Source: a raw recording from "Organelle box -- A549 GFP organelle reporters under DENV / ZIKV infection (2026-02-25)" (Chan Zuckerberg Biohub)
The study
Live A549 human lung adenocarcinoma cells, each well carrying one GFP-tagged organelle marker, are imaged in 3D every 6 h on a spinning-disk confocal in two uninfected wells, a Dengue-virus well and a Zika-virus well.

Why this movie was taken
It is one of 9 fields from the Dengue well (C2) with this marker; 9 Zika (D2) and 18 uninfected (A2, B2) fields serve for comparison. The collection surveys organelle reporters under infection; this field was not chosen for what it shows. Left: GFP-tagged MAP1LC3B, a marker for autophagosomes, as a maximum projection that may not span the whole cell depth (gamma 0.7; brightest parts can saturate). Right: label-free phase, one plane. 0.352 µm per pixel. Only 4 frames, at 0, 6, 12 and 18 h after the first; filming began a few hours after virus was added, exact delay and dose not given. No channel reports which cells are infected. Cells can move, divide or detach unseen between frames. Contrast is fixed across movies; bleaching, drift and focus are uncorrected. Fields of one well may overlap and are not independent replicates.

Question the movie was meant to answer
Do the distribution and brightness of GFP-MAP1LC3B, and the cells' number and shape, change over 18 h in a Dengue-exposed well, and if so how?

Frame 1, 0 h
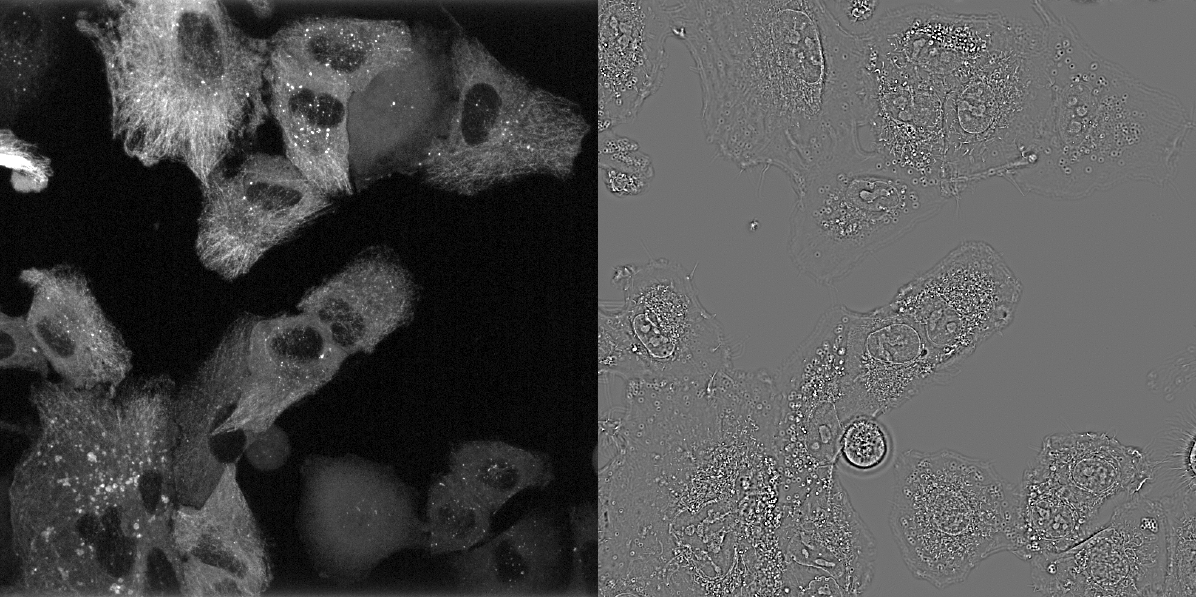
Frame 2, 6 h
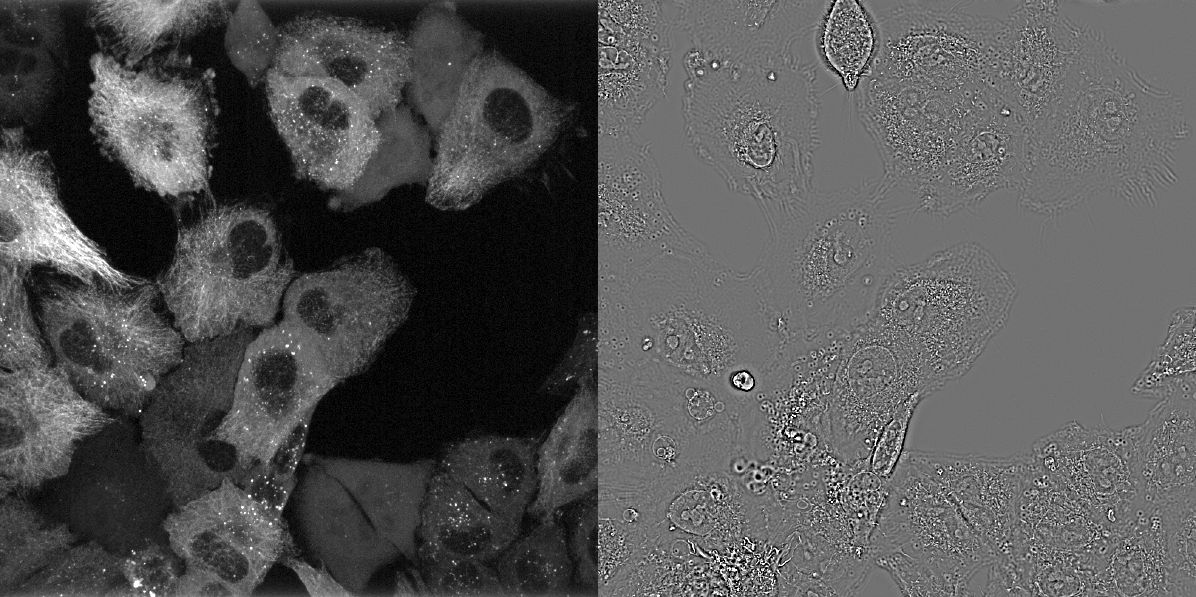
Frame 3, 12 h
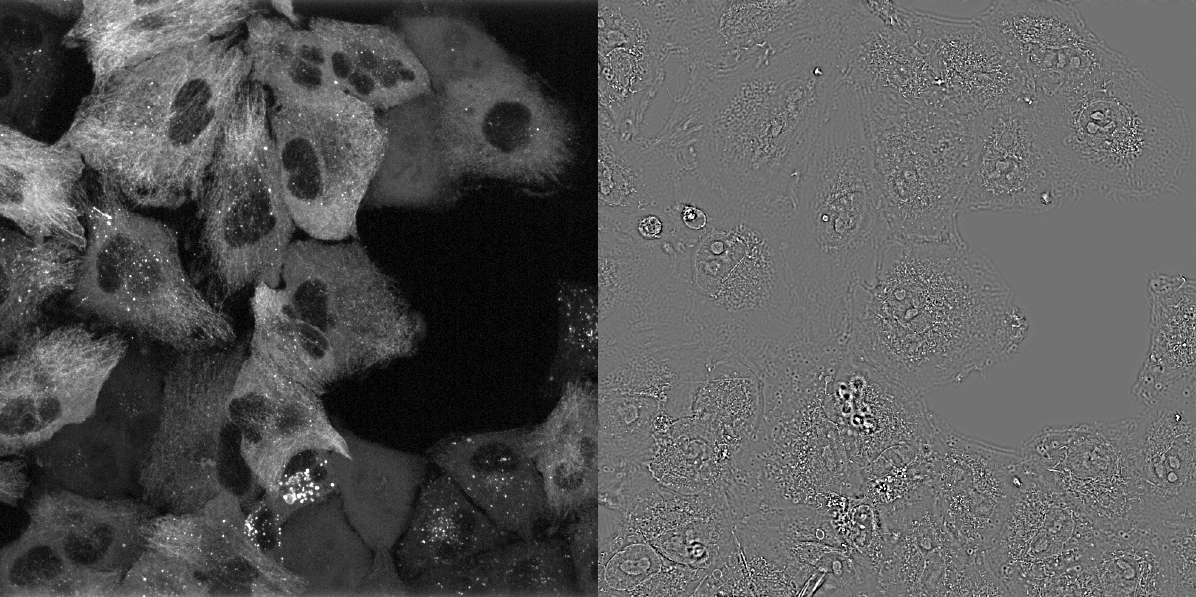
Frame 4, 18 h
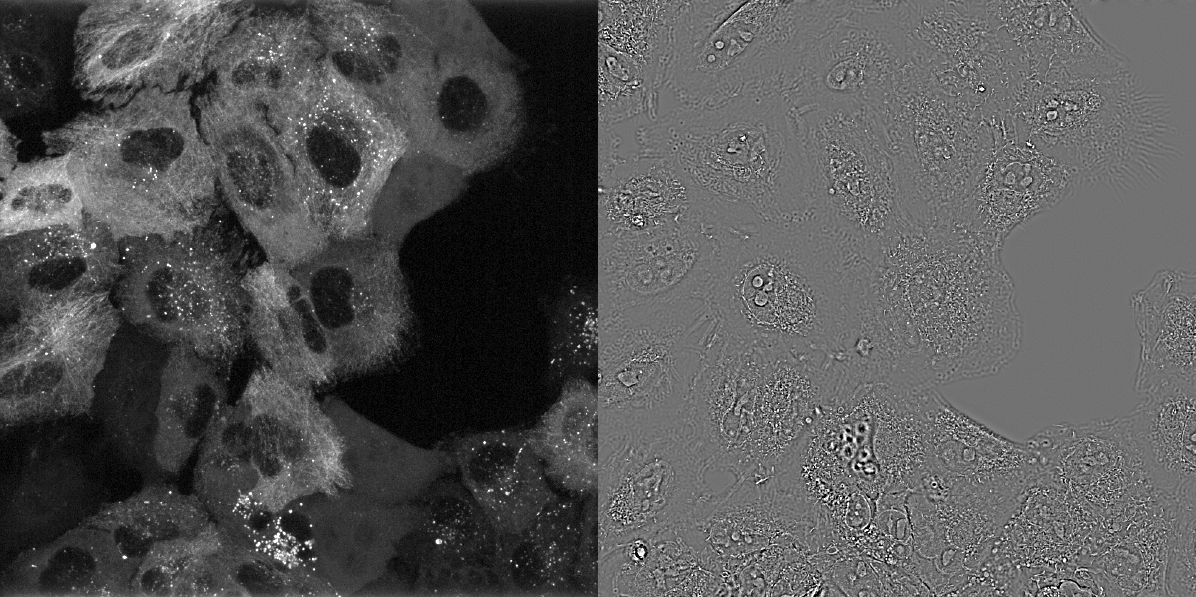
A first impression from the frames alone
Spots rise sharply in some cells while touching neighbours stay spot-poor. Spots around the nucleus of one upper cell more than double between 12 and 18 h and others gain less, while the outermost cell becomes even and spot-poor. Neighbours share medium and imaging dose, so a uniform starvation or light effect should be less patchy. Patchy infection is one candidate; cell-cycle phase, reporter level and blocked clearance are others. The notes found higher bright-spot growth in three Dengue fields than in three uninfected ones, but with overlap and a single Dengue well.

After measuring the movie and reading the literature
Autophagy spots rebound in one cell; neighbours mislead
One cell in a Dengue-exposed well more than doubled its autophagy-marker spots between 12 and 18 hours, but it was as densely spotted at the start, similar jumps occurred in 2 of 35 uninfected cells, and two of its spot-free neighbours may carry a marker that does not work normally, so the patchiness cannot be read as infection.

Whether infection caused this cannot be tested here: no channel marks virus, one GFP tag cannot separate formation from clearance, and cells are followed across 6 h gaps by inference.

GFP-LC3B makes bright spots where it gathers on autophagosomes and related vesicles. One cell's gain in spots is real: 24 to 53 per 1000 µm² between 12 and 18 h with steady median brightness, robust to threshold, outline and blur. A maximum projection covering part of the cell's depth could still contribute.

The earlier frames change its meaning. The presumed same cell line had 46 and 51 spots per 1000 µm² at 0 and 6 h, so density dipped and came back. Its total and its brightest spots did end higher than before. The upper pair, one cell until 6 h, dips too; autophagosome formation is shut down in mitosis and restored afterwards, so recent division may contribute there. The outermost cell lost spots mainly before 12 h.

The two dim neighbours are doubtful comparators. They are spot-poor from their first outlined frame, their GFP fills the nucleus (ratio 1.02-1.19 against 0.14-0.26 in two ordinary cells), and no filaments show. Similar cells occur in one uninfected field. Pasted-in spots would have been detected. I infer a reporter variant passed to daughters, but EGFP-LC3 can enter nuclei normally, and the uninfected example had 15 weak spots at first.

I then counted every cell that I could match by eye. Gains of at least 2-fold and 15 spots occurred in 2 of 12 cells in this field, 0 of 10 in another Dengue field and 2 of 35 in three uninfected fields, one of those two being uncertain in identity. The target's gain was the largest of 57, narrowly above the uninfected maximum (+25 against +23). These numbers cannot separate the rates. One uninfected field is as rich in spots as this one, but two are poorer and the other Dengue field is richer, so a modest effect of infection or well remains possible.

Wide variation among uninfected single cells is known, as is a rise in LC3 puncta in Dengue-infected A549 cells. The best account, at 0.7, is ordinary variation beside possible reporter variants; infection stands at 0.15. Practically, cells with even, nucleus-filling GFP should be set aside before spots are scored per cell. Viral antigen staining at the end and a clearance block would decide the rest.

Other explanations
These can overlap, so the figures are not exclusive.

Dengue infection of individual cells. 0.15. For: more LC3 puncta in DENV2-infected A549 cells; the largest gain of 57 was in a Dengue-well field, and DENV_1 is spot-rich. Against: no infection marker; 2 of 35 uninfected cells also jump; DENV_1 had 0 of 10 sharp gains and a median change of -3.5.

Recovery after division. 0.25 as a contributor. For: the upper pair follows one cell at 6 h and is low at 12 h; autophagosome formation is repressed in mitosis and restored afterwards. Against: no division of the target was seen, and that paper warns against LC3 puncta as the readout there.

Slower clearance rather than more formation. Cannot be separated with one GFP tag; no probability given.

Cell swap between frames. 0.15. For: the left cell at 18 h has a smooth tail like the bright cell at 12 h, so the two could have exchanged places. Against: a speckled nucleus and a bright phase particle left of it stay with the left cell. If swapped, the rise would be 39 to 53 per 1000 µm² instead of 24 to 53.

Focus, threshold or outline error. 0.03: equal texture, six thresholds, jittered outlines. Projection: a maximum projection that may not span the cell can miss spots or add those of overlapping cells, and a change of cell height or depth could mimic part of the rise; equal texture argues against blur but not against a shifted depth range. 0.1. Saturation (0.07-0.14% of pixels) limits brightness more than counts.

Starvation or light acting on all cells. Not excluded: two dim neighbours are doubtful reporters.

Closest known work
Nearest: PMC7679376 (opened in passages): autophagosome content is highly variable between single uninfected human mammary cells carrying RFP-GFP-LC3B. Same kind of heterogeneity; differs in cell type, mostly sorted cells rather than a followed cell.

PMC8540618 (opened in passages): LC3 puncta and LC3-II increase in DENV2-infected A549 cells. Same cell line; differs in fixed cells, antibody staining, 36 h, viral proteins stained.

PMC7138195 (opened in full): autophagosome synthesis repressed in mitosis, restored afterwards. Bears on the dip.

PMC2843706 (opened in passages): EGFP-LC3 is normally in nucleus and cytoplasm and leaves the nucleus with mutant Atg4B. So nuclear filling alone does not show a faulty reporter.

Left as new: only the practical note about dim, nucleus-filled cells in this collection.

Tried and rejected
Focus, outline and threshold as causes of the rise: rejected. Missed detection in the dim cells: rejected for spots at least half as bright. A consistent Dengue excess of spots: not established, since one uninfected field overlaps and two are lower. Uninfected cell C as a clean example: withdrawn after an identity check. Frequency test: matches were made by eye and discs include parts of neighbours, so it is a rough count from 1 Dengue and 2 uninfected wells. A check gave no output and was rerun as a check.

